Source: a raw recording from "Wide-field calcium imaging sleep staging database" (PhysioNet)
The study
A collection of GCaMP recordings of the dorsal cortex of 12 mice at 16.81 Hz, with each 10 s epoch scored by the authors as wake, NREM sleep, REM sleep or artefact. The collection pairs wide-field calcium imaging with sleep staging.

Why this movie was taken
It is one recording of many, not chosen for what it shows. It is one minute of mouse Ms12; all six 10 s epochs were scored awake. No stimulus or treatment is mentioned. Single panel, front of the brain apparently up, black outside the brain. Grey level reports the GCaMP calcium signal as processed by the authors: mid-grey is baseline, white +2.1%, black -2.1%, one contrast for the whole movie, set for this movie alone. Single cells are not resolved. The whole-brain mean appears to have been removed, so activity shared by the whole cortex is hidden and regions can look opposed. 504 frames cover 0 to 60 s (about 0.12 s apart), each the mean of 2 original frames, enlarged 4-fold. Spatial scale, GCaMP version and promoter are not given.

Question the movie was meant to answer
How does the calcium signal vary across the dorsal cortex, in space and time, during this minute, and how does that relate to the scored state?

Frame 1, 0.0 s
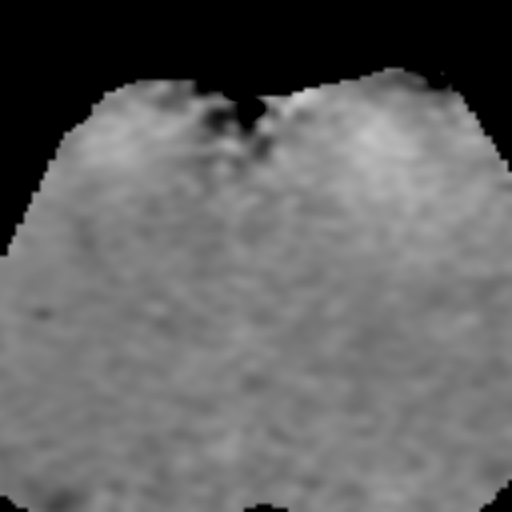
The dorsal cortex of an awake mouse is seen from above, with both hemispheres in view: frontal and motor areas toward the nose, somatosensory areas behind and to the sides, visual and retrosplenial areas at the back. When cortical neurons fire, calcium enters through voltage-gated channels and synaptic receptors and binds GCaMP, so each patch reports the pooled activity of many cell bodies, dendrites and axons, smoothed by the sensor's slow decay. Callosal fibres link matching areas across the midline, and thalamic and neuromodulatory inputs set the overall state. In other awake mice, cortical activity shifts among such networks with movement, whisking and arousal; this minute tests how that looks here without any stated stimulus.

At this moment the cortex is only weakly differentiated by region, though with the whole-brain mean apparently removed it cannot be called quiet. Frontolateral cortex in both hemispheres sits modestly above baseline, about 0.6% on one side and 0.3% on the other, while central and posterior cortex stays close to baseline with fine mottling that is probably noise. The paired pattern suggests coupled frontal or motor activity, perhaps linked to movement, which was not recorded here. The sharp contrasts at the anterior midline probably come from large vessels or tissue motion rather than neurons.

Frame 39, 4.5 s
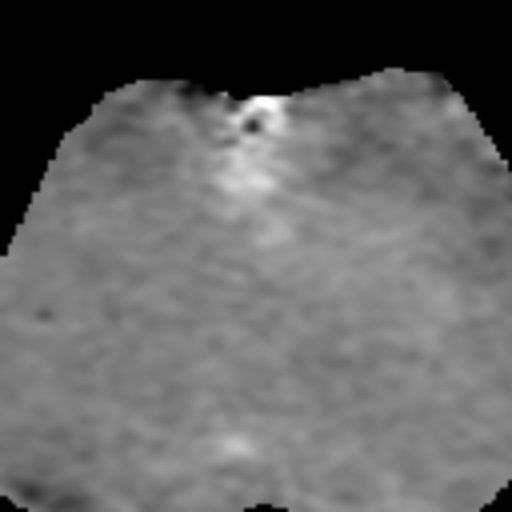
The awake cortex shifts between two regional patterns within about a second. The frontolateral elevation seen at the start is gone by 0.7 s, when medial frontal cortex and a small posterior midline zone rise together. The pair lasts until about 2.5 s, with medial frontal cortex strongest near 1.4 s. The posterior zone then fades, and by 3.8 s frontolateral cortex brightens again, more strongly in the same hemisphere as before, while posterior cortex dips. Medial frontal cortex stays raised, so the two patterns overlap. By 4.5 s frontolateral cortex has fallen below baseline and the posterior midline signal is back.

Retrosplenial cortex and medial motor cortex (M2) are reciprocally connected [PMC12014379], which could tie the two ends of the midline together. But this posterior zone sits at the rear midline, near the confluence of the venous sinuses. It lies behind the paired patches beside the midline that are active in this mouse's REM sleep, and those are more likely retrosplenial cortex. Sinus blood or motion is therefore a serious alternative to firing. In other mice frontolateral motor areas engage with orofacial movement, so brief movements could drive the switches, but that is a guess. The sharply flickering anterior tip also favours vessels or motion.

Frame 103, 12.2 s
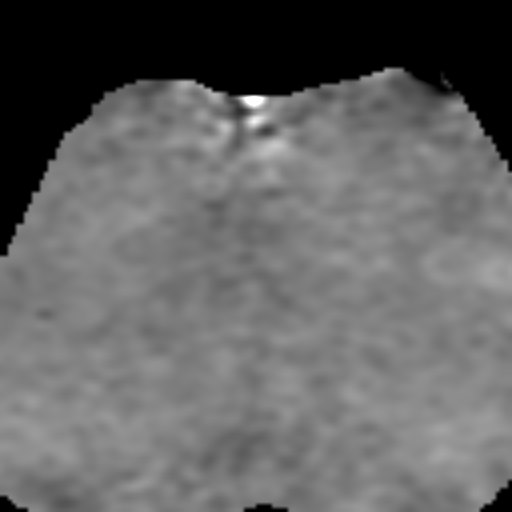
The midline pair rises once more and then reverses, with sensorimotor cortex engaging in between. By 5.8-6.4 s medial frontal cortex and the posterior midline zone have both strengthened, the posterior signal spreading sideways. By 7.0 s both are near baseline, while lateral, probably somatosensory, cortex is slightly raised, mainly in one hemisphere. Medial frontal cortex recovers within a second and stays up past 9 s, the posterior zone following more weakly. Broad paired bands, probably spanning motor and somatosensory cortex, brighten from about 8.8 s and remain as patches at 9.8 s while the midline weakens. Medial frontal cortex peaks again at 10.2-10.7 s, and by 11.7 s both ends have sunk, the posterior one below baseline.

The two ends rise and fall closely together and differ mainly in strength. Shared neural drive would do this, but so would blood or motion along a shared sinus.

The paired lateral patches fit callosal coupling or shared thalamic input, perhaps during whisking or limb movement, though mean removal could create part of their opposition to the midline. The anterior tip swings between extremes but partly covaries with the medial frontal cortex behind it, so motion or vessels may leak into that signal. All this occurs within scored wakefulness, so the state label alone does not explain these shifts.

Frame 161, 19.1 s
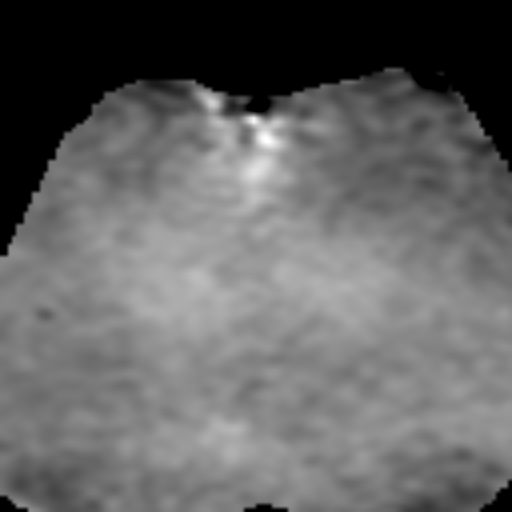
Frontolateral and sensorimotor cortex take turns, while a brief physical disturbance crosses the midline. Medial frontal cortex rises at 13.4 s with little posterior response. By 14.4 s the midline behind it is low along its length, just after frontolateral cortex of one hemisphere peaks at about 0.7%.

At 15.0 s medial frontal and central midline cortex jump up within about 0.2 s. One posterior edge brightens as the opposite one darkens, and a lateral focus and sensorimotor cortex of one hemisphere are raised. By 15.4 s a narrow low strip runs the midline instead. A straight strip, paired edge changes and so fast a flip favour brain shift or sinus blood, perhaps during a body movement; the bright edge fades over about two seconds, as a held displacement might. The raised sensorimotor cortex outlasts the flip and may be movement-related firing.

Medial frontal cortex and the posterior midline zone are then raised together, most at about 16.2 s. Sensorimotor cortex of one hemisphere is still raised at 15.6 s. Frontolateral cortex of both is faintly raised at 16.8 and 17.6 s, and broad paired central patches, probably limb sensorimotor cortex, reach about 0.4-0.5% by 19.1 s, when frontolateral and posterolateral, probably visual, cortex are low. Different movements could recruit these lateral areas through thalamic and corticocortical input, but behaviour was not recorded.

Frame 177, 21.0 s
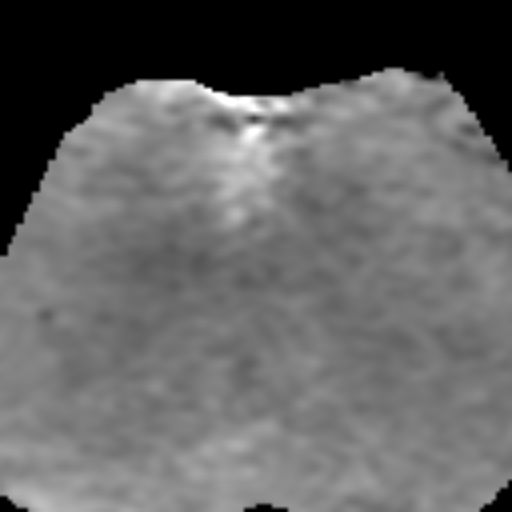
Sensorimotor cortex disengages within about half a second, leaving medial frontal cortex as the main raised site. The paired central patches are still equal at 19.3 s, when a narrow low strip runs straight down the midline, the posterior midline zone drops by about 1% from its level at 19.1 s, and one posterior edge brightens abruptly. The strip's straightness and speed, with the edge change, repeat the disturbance at 15.0-15.4 s and favour motion or sinus blood. The patches then become lopsided, and by 19.4-19.5 s one hemisphere stays raised from sensorimotor cortex back toward visual cortex. That elevation fades through 19.7 s, and by 21.0 s central cortex on both sides is slightly below baseline.

Medial frontal cortex and the posterior zone dip together with the strip, recover together by 19.7-20.0 s, and are both still raised at 21.0 s, the posterior one more weakly. They move closely, but because both dip with the strip, part of that shared change is probably physical rather than cingulate-retrosplenial drive.

A brief movement ending, with its thalamic and corticocortical drive falling away, could explain the sensorimotor decline, though mean removal may produce part of the final dip.

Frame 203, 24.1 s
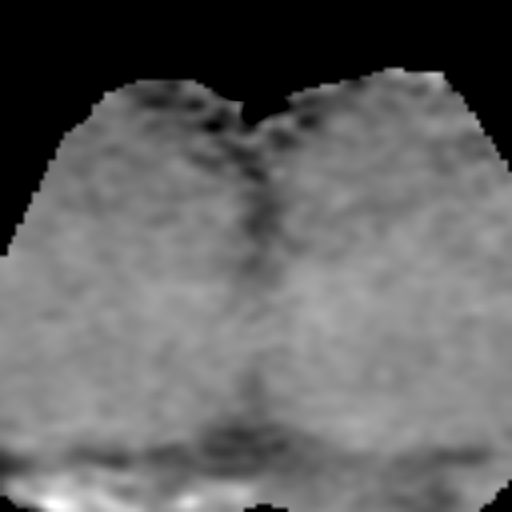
The midline pair is interrupted, re-forms for about a second and then collapses. Medial frontal cortex weakens and spreads toward one hemisphere by 22.1 s. At 22.3 s a narrow low runs down the midline to a dark focus of about -1% near the sinus confluence, with a posterior edge again changing, and a tenth of a second later it has mostly gone. That speed and layout point to sinus blood or motion, as at 15.4 and 19.3 s.

Medial frontal cortex is then strongly raised from 22.5 to 23.7 s, with one brief joint dip at 22.6 s, and by 23.2 s the posterior midline signal equals it. Reciprocal cortical drive could contribute, but the posterior signal sits where the dark focus was, so venous change is at least as likely. By 23.6 s sensorimotor cortex is low on both sides, much more in one hemisphere, while posterior, probably visual, cortex is slightly raised, so lateral cortex does not simply follow the midline.

By 24.1 s both midline sites are well below baseline and central cortex is mildly raised on both sides. Falling firing could contribute, but a narrow low strip follows the midline and a low band with a bright rim crosses the posterior edge. That layout matches the sagittal and transverse sinuses, so brain motion or venous blood change, perhaps during a movement, probably explains much of it.

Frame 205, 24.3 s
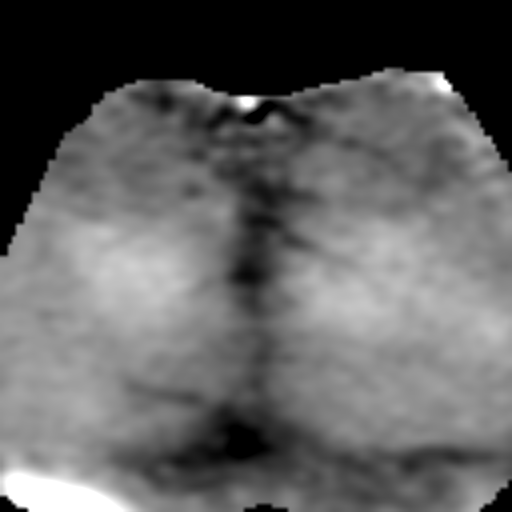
A physical disturbance of the brain or its veins intensifies, and sensorimotor cortex of both hemispheres rises with it. By 24.2 s broad paired patches in central cortex, probably limb and trunk areas, jump to about 0.9%, and they persist at 24.3 s while frontal cortex stays lower. Their smooth, mirrored form fits shared thalamic or callosal drive during a movement. But they jump in the same tenth of a second as the midline drops, so removal of the brain mean or the disturbance itself may supply part of their size.

The midline and posterior lows deepen sharply by 24.2 s, to about -2% at the presumed sinus confluence and strongly along one transverse sinus. By 24.3 s that transverse arm has receded and thin branching lines resembling cortical veins appear beside it, while the middle of the sagittal strip deepens further. This vascular layout supports blood or motion over retrosplenial silencing. Body movement can shift the brain or raise venous pressure, and something similar may be happening here. The posterior corner's saturated brightening is probably also displacement.

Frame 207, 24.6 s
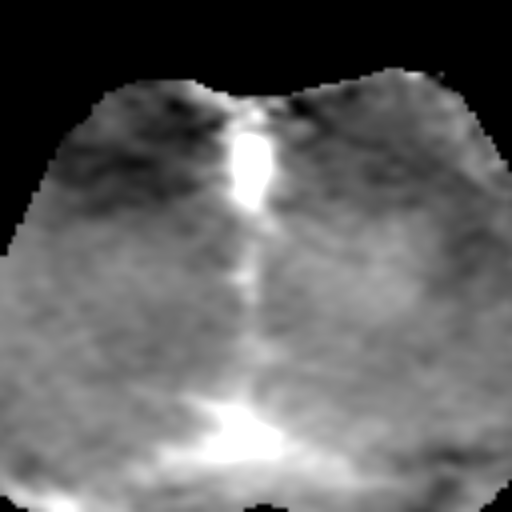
The midline flips from strongly low to strongly raised in about 0.1 s, more likely because blood or brain position rebounds than because the cingulate-retrosplenial network fires. By 24.5 s medial frontal cortex and the presumed sinus confluence are both above baseline. By 24.6 s both saturate, joined by a thin bright strip, and the posterior signal sends out vein-like arms in the layout that was low at 24.3 s. Venous sinuses emptying, or the brain shifting back, could invert the same vessels. Medial frontal neurons may add real activity, since this area rose repeatedly before, but its share cannot be separated here.

The paired sensorimotor patches nearly vanish in the same step, by 24.5 s, with one returning in one hemisphere at 24.6 s. GCaMP6 in mouse cortex takes about 0.14-0.5 s to fall by half [PMC4177405], so a full loss in about 0.1 s cannot be firing alone; motion, blood or signal correction must have contributed. Frontolateral cortex falls progressively, to about -1.3% in one hemisphere, which could be reduced firing, blood, or mean removal offsetting the midline surge.

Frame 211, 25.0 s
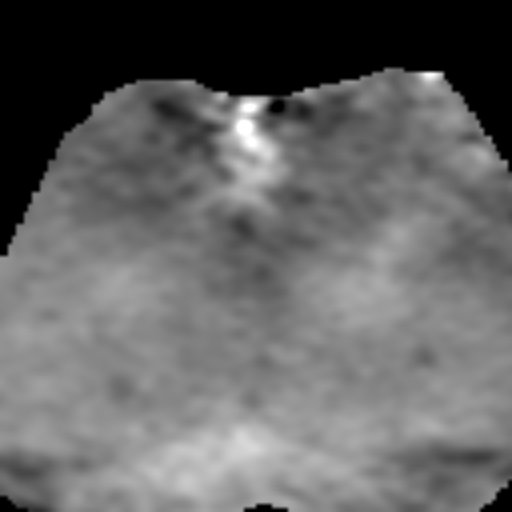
The midline disturbance weakens over about 0.4 s but rebounds once, while sensorimotor cortex of both hemispheres briefly brightens between its surges. The thin midline strip is nearly gone by 24.7 s. Medial frontal cortex and the posterior midline signal dim together by 24.8 s, surge together at 24.9 s with the posterior arms back, and drop together by 25.0 s, leaving a faint, broad posterior elevation and a medial frontal signal broken into fine streaks. This repeated joint swing, too quick and patchy for GCaMP alone, suggests sinus blood or the brain itself rocking back and forth, perhaps with body movement.

The paired central patches are clear at 24.7-24.8 s, when the midline is weaker, and fade at 24.9 s as it surges. Their return in similar places keeps movement-related drive through thalamic or callosal input plausible, but their opposite timing to the midline means mean removal or the disturbance may also shape them. Frontolateral cortex recovers only partway, still about 0.3-0.5% below baseline at 25.0 s, more in one hemisphere. If the mean was regressed separately from each point, as this laboratory has done elsewhere [PMC5648115], it could carve part of that local low; reduced firing or blood change could also explain it.

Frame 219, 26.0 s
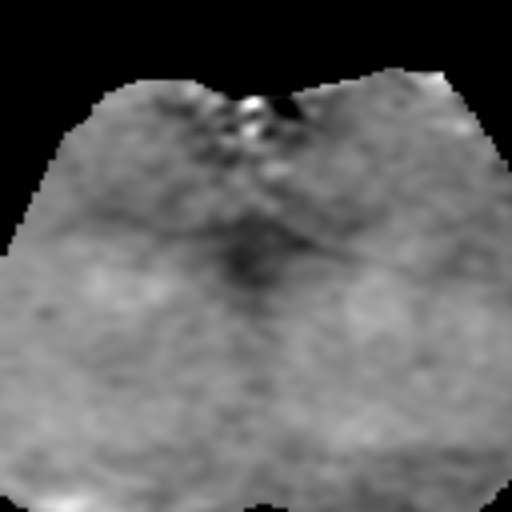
The midline disturbance recurs and then fades, while sensorimotor cortex of both hemispheres brightens again as it weakens. At 25.3-25.4 s medial frontal cortex and the posterior midline surge together, the latter with arms resembling those at 24.6 and 24.9 s, which again suggests displaced or emptying sinuses. The posterior signal shrinks from 25.5 s and is below baseline by 25.9 s, while the medial frontal signal breaks into spots.

The paired central patches are nearly absent during the surge, return at 25.4-25.5 s, stay clearest in one hemisphere to 25.9 s and weaken by 26.0 s. Because they outlast the midline surge by about half a second, some sustained firing during movement is plausible, though the movement is a guess and the patches repeatedly brighten as the midline falls.

Between them, central midline cortex sinks from 25.5 s to about -1.2% and stays low, with thin dark lines running outward that resemble tributary veins. Blood filling those veins could absorb light there; reduced firing in medial motor cortex could contribute but would not explain the lines.

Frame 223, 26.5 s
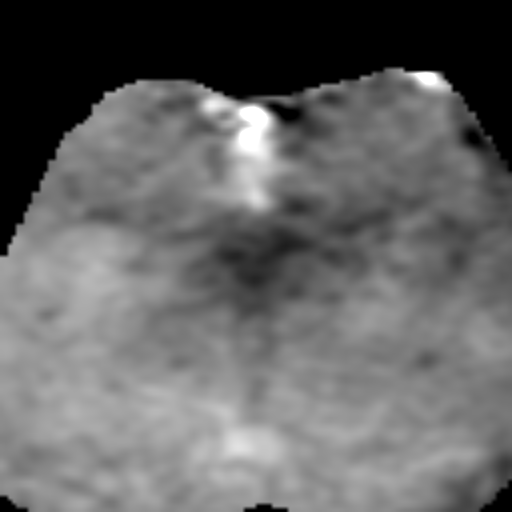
The midline pair surges again within about a quarter of a second, medial frontal cortex leading the posterior signal by roughly 0.1 s. Medial frontal cortex climbs from scattered spots at 26.0 s through a patchy rise at 26.2 s to a saturated column by 26.4 s, while the posterior midline is moderately raised at 26.4 s and clear at 26.5 s. It lacks the continuous bright strip and wide arms seen at 24.6 s, so recruited firing is possible, but it returns at the same sites little more than a second after the previous surge, and sinus blood or motion remains as likely. Bright and dark spots side by side at the anterior tip still suggest motion there.

Central midline cortex between them stays low and spreads into one hemisphere, with dark lines still running outward. Its second-long persistence fits slower venous filling, possibly with reduced motor firing, better than a momentary brain shift.

Sensorimotor cortex becomes lopsided: the hemisphere under the spreading low sinks below baseline by 26.5 s, while the other stays raised, with a broad elevation back toward its posterolateral, probably visual, cortex. Waning movement drive or overlying blood could explain the loss, and the one-sided posterior rise could be firing or mean removal.

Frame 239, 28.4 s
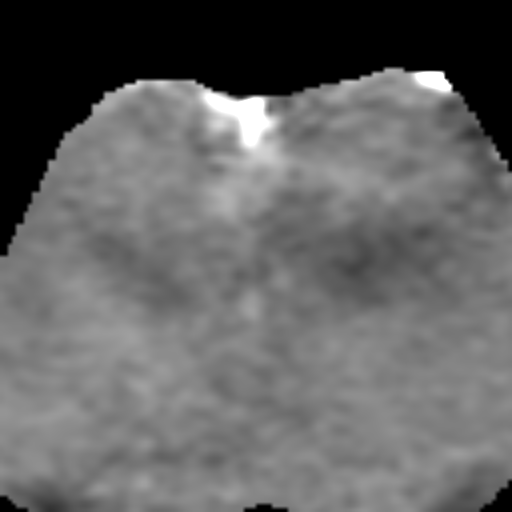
The midline pair drops, surges to its widest and then subsides over about 1.5 s, the posterior part first. At 26.6 s the posterior signal falls within about 0.1 s from clearly raised to about -0.5%, and a dark line follows the rear midline at 26.7 s. By 26.8-27.0 s both sites are strongly raised again, medial frontal cortex at a saturated maximum. So fast a drop is not GCaMP decay and again suggests sinus blood or motion.

The posterior signal then weakens by 27.4 s, and the medial frontal signal retreats forward, leaving a fading halo by 28.4 s. This slower decline would fit falling firing, though slow blood change could look alike. The still-saturated anterior tip changes shape at the brain's edge, so motion or vessels probably contribute there.

One hemisphere's posterolateral elevation peaks at about 0.8% at 26.7 s and is gone by 27.4 s, while sensorimotor cortex falls below baseline on both sides by 26.9 s. Central cortex meanwhile changes from a midline low to paired lows: the midline recovers, leaving two smooth patches by 28.0 s, deeper in one hemisphere by 28.4 s. The dark lines have faded, so venous filling does not cover this later phase. The patches lie near or just medial to the sensorimotor areas raised about 2 s earlier. Reduced firing after a movement could explain them, as could delayed arterial dilation adding light-absorbing blood that was incompletely corrected.

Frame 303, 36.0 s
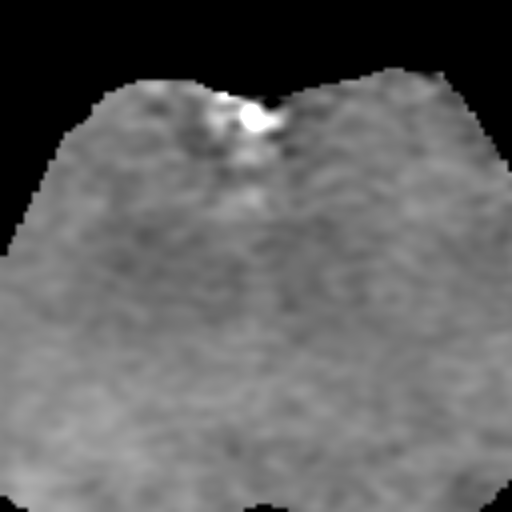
Sensorimotor cortex sinks on both sides and then hands over to a strong frontolateral burst. Medial frontal cortex stays raised from 28.4 to 32.5 s rather than re-engaging, and the posterior midline signal joins it at about 30.8 s and 32.2 s. The paired central lows nearly vanish at 29.7 s, return by 30.9 s and are deepest, about -0.7% on both sides, at 32.8 s.

At 33.0 s frontolateral cortex of both hemispheres rises to about 0.6%, while medial frontal cortex falls to near baseline and the posterior midline below it. A bout of orofacial movement could drive this through thalamic and callosal input, but that is a guess. A weaker paired frontolateral rise follows at 34.8 s. By 33.5 s the central low is deeper in the hemisphere opposite to the one at 28.4 s, so a single post-movement decline fits poorly; fluctuating sensorimotor firing or incompletely corrected blood volume is plausible, and the removed mean hides whether firing fell absolutely.

At 35.2 s medial frontal cortex jumps up and drops again within 0.1-0.2 s, a posterior edge brightens, and by 35.4 s a dark focus sits near the sinus confluence. This resembles the disturbances at 15.0-15.4, 19.3 and 22.3 s and again favours motion or venous blood. By 36.0 s only a weak medial frontal signal and faint central lows remain.

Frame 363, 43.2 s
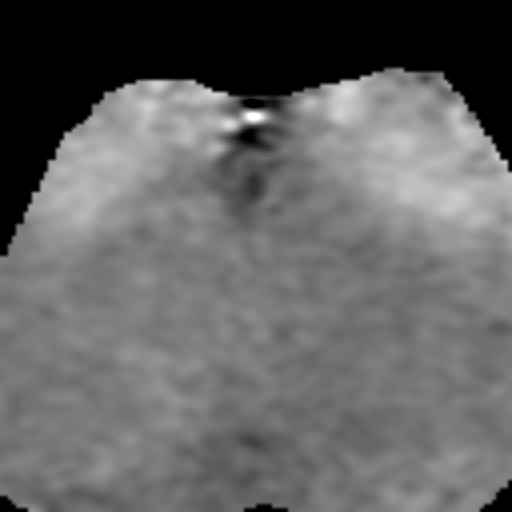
Frontolateral cortex fluctuates strongly, and it ends active while the midline is low. Both hemispheres rise frontolaterally from 37.2 s to a peak near 37.7 s, are low at 38.4 s, raised at 39.2-39.6 s, near baseline at 40.8 s and briefly low at 41.5 s, then form broad paired bands of about 0.6-0.7% by 43.2 s. Central cortex swings roughly the opposite way: low at 37.2 s, raised back toward posterolateral cortex at 38.4 s, and partly low again at 39.6 s. Bouts of orofacial movement or whisking could drive the frontolateral rises through thalamic and callosal input, but that is a guess.

Medial frontal cortex and the posterior midline zone are low together at about 37.0-37.5, 42.0 and 43.2 s. Averaged over a few seconds, medial frontal cortex passes from above to below baseline at about 38 s, the middle of a slow decline that began near 32 s. Reduced firing there is possible. Blood volume or motion along the sinus could lower both sites together, and a regressed mean could deepen them. The thin raised midline strip at 37.2 s better fits the sinus than neurons. The saturated anterior tip keeps flipping quickly.

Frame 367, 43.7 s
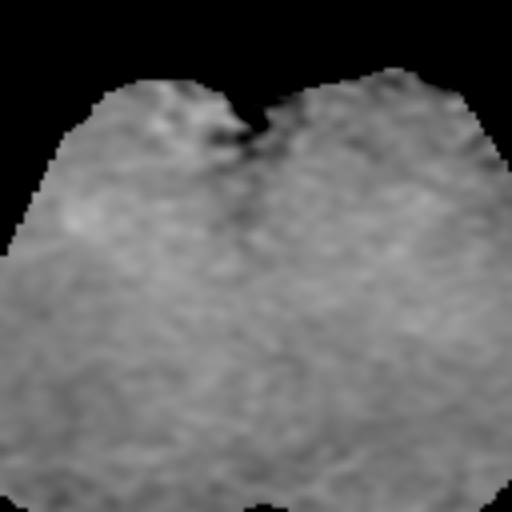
Frontolateral cortex disengages in both hemispheres within about 0.4 s, and the midline lows lift alongside it. The paired bands hold at 43.3 s, contract by 43.4 s to a patch at the rear of each, and are gone by 43.5 s; only a small patch in one hemisphere remains at 43.7 s. This near-mirrored shutdown fits a shared drive ending, perhaps thalamic and callosal input during a brief orofacial movement. The last step, from about 0.5% to baseline in 0.12 s, is faster than the 0.14-0.5 s half-decay of GCaMP6 in mouse cortex [PMC4177405]. Blood, motion or mean correction must therefore have sharpened it.

The posterior midline zone becomes level with its surroundings by 43.5 s, and the medial frontal low shrinks to a faint trace. All these changes fall in the same frame as the frontolateral drop, so the midline and frontolateral areas may be released together, or one shared correction may have moved both. Central cortex ends slightly raised on both sides, either from mild sensorimotor activity or because mean removal lifts cortex as the frontolateral signal falls. The anterior tip also flips, again favouring vessels or motion there.

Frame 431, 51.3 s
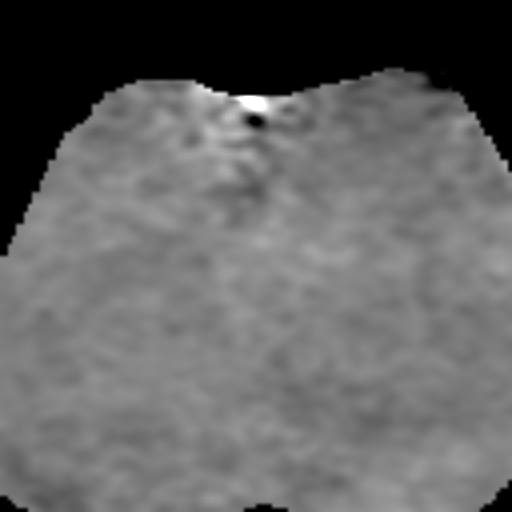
The cortex drifts toward a weakly patterned state after another frontolateral swing. Medial frontal cortex and the posterior midline zone return to about baseline or slightly above at 45.3-46.0 s, when frontolateral cortex is low on both sides. Then both midline sites drop to about -0.7% by 46.8 s as frontolateral cortex rises to 0.3-0.4% in both hemispheres. This mirrored swing fits another bout of shared drive, perhaps orofacial, and it repeats the pairing of a frontolateral rise with a midline low seen at 43.2 s. The two areas may be opposed, though mean removal could exaggerate it.

Medial frontal cortex then stays mostly near -0.5% until it fades to a small trace by 51.3 s, with the posterior zone less deeply low. Reduced arousal-related drive is possible, but the low is streaky, adjoins the flickering tip and ends near the sinus confluence behind, so vessels or motion could contribute.

Lateral, probably somatosensory, cortex of one hemisphere is raised at its edge at 46.2-46.4 s and again at about 48.9 s, each by about 0.5%, then falls to near baseline by 50.0 s. Its one-sidedness could reflect contralateral whisker or face input, which is a guess. By 51.3 s most cortex is nearly uniform; the removed mean prevents calling it silent.

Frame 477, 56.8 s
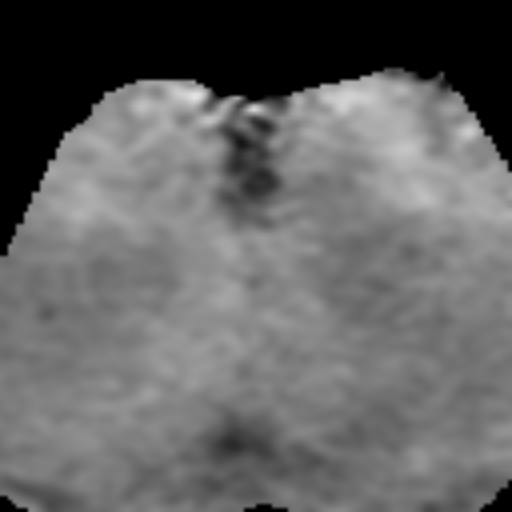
The midline pair drops out repeatedly, with sensorimotor cortex rising in between and frontolateral cortex joining only at the end. Medial frontal cortex and the posterior midline zone are low together at 52.2 s, deeply at 54.8-55.0 s and again at 56.8 s, with the posterior low gone at 55.7 s. Sensorimotor cortex of both hemispheres rises clearly at 53.0 s, to about 0.5%, and stays raised to about 54 s while frontolateral cortex is low. Limb or body movement could recruit it, but that is a guess.

At 55.0 s a faint low runs the whole midline to a dark focus near the sinus confluence. About 0.1 s later medial frontal and central midline cortex flip to clearly raised, and in the next tenth of a second medial frontal cortex falls to about -1.2%. Flips this fast exceed GCaMP decay, so venous blood or motion probably dominates there. Paired sensorimotor patches of about 0.5% accompany the flip, with a posterolateral patch in one hemisphere, and outlast it by about half a second, so movement-related firing may be included.

By 56.8 s frontolateral cortex is raised on both sides, more in one hemisphere, above weak central lows. That resembles 43.2 s and could reflect renewed orofacial movement. Because the midline also dips at 55.0 s without a clear frontolateral rise, the two are not simply opposed.

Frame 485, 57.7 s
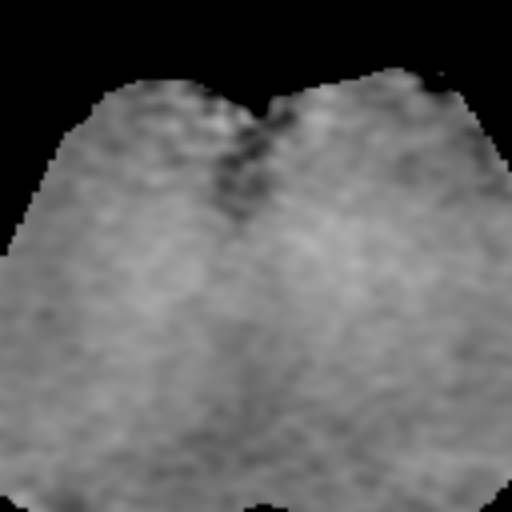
The cortex swaps its frontolateral pattern for a central one in about half a second, much as it did at 43.2-43.7 s. Frontolateral cortex is still raised on both sides at 57.1 s, when medial frontal cortex and the posterior midline zone are at their lowest, near -1%. It is fading by 57.3 s and near baseline by 57.4 s. The central lows lift over the same period, leaving broad patches of about 0.4-0.5% in both hemispheres by 57.5-57.7 s. Sensorimotor firing is probably rising as drive to frontolateral areas ends, perhaps after a brief orofacial movement, although mean removal could add to the swap. This decline, spread over several tenths of a second, fits GCaMP decay better than the abrupt step at 43.5 s did.

Both ends of the midline recover together but incompletely: the posterior low is diffuse by 57.4 s, both are at about half their depth or less by 57.6 s, and medial frontal cortex is still patchily low at 57.7 s. This repeat restores some support for a linked release of frontolateral and midline areas. Motion or blood along the sinus probably contributes to the shared low, especially near the flickering anterior tip.

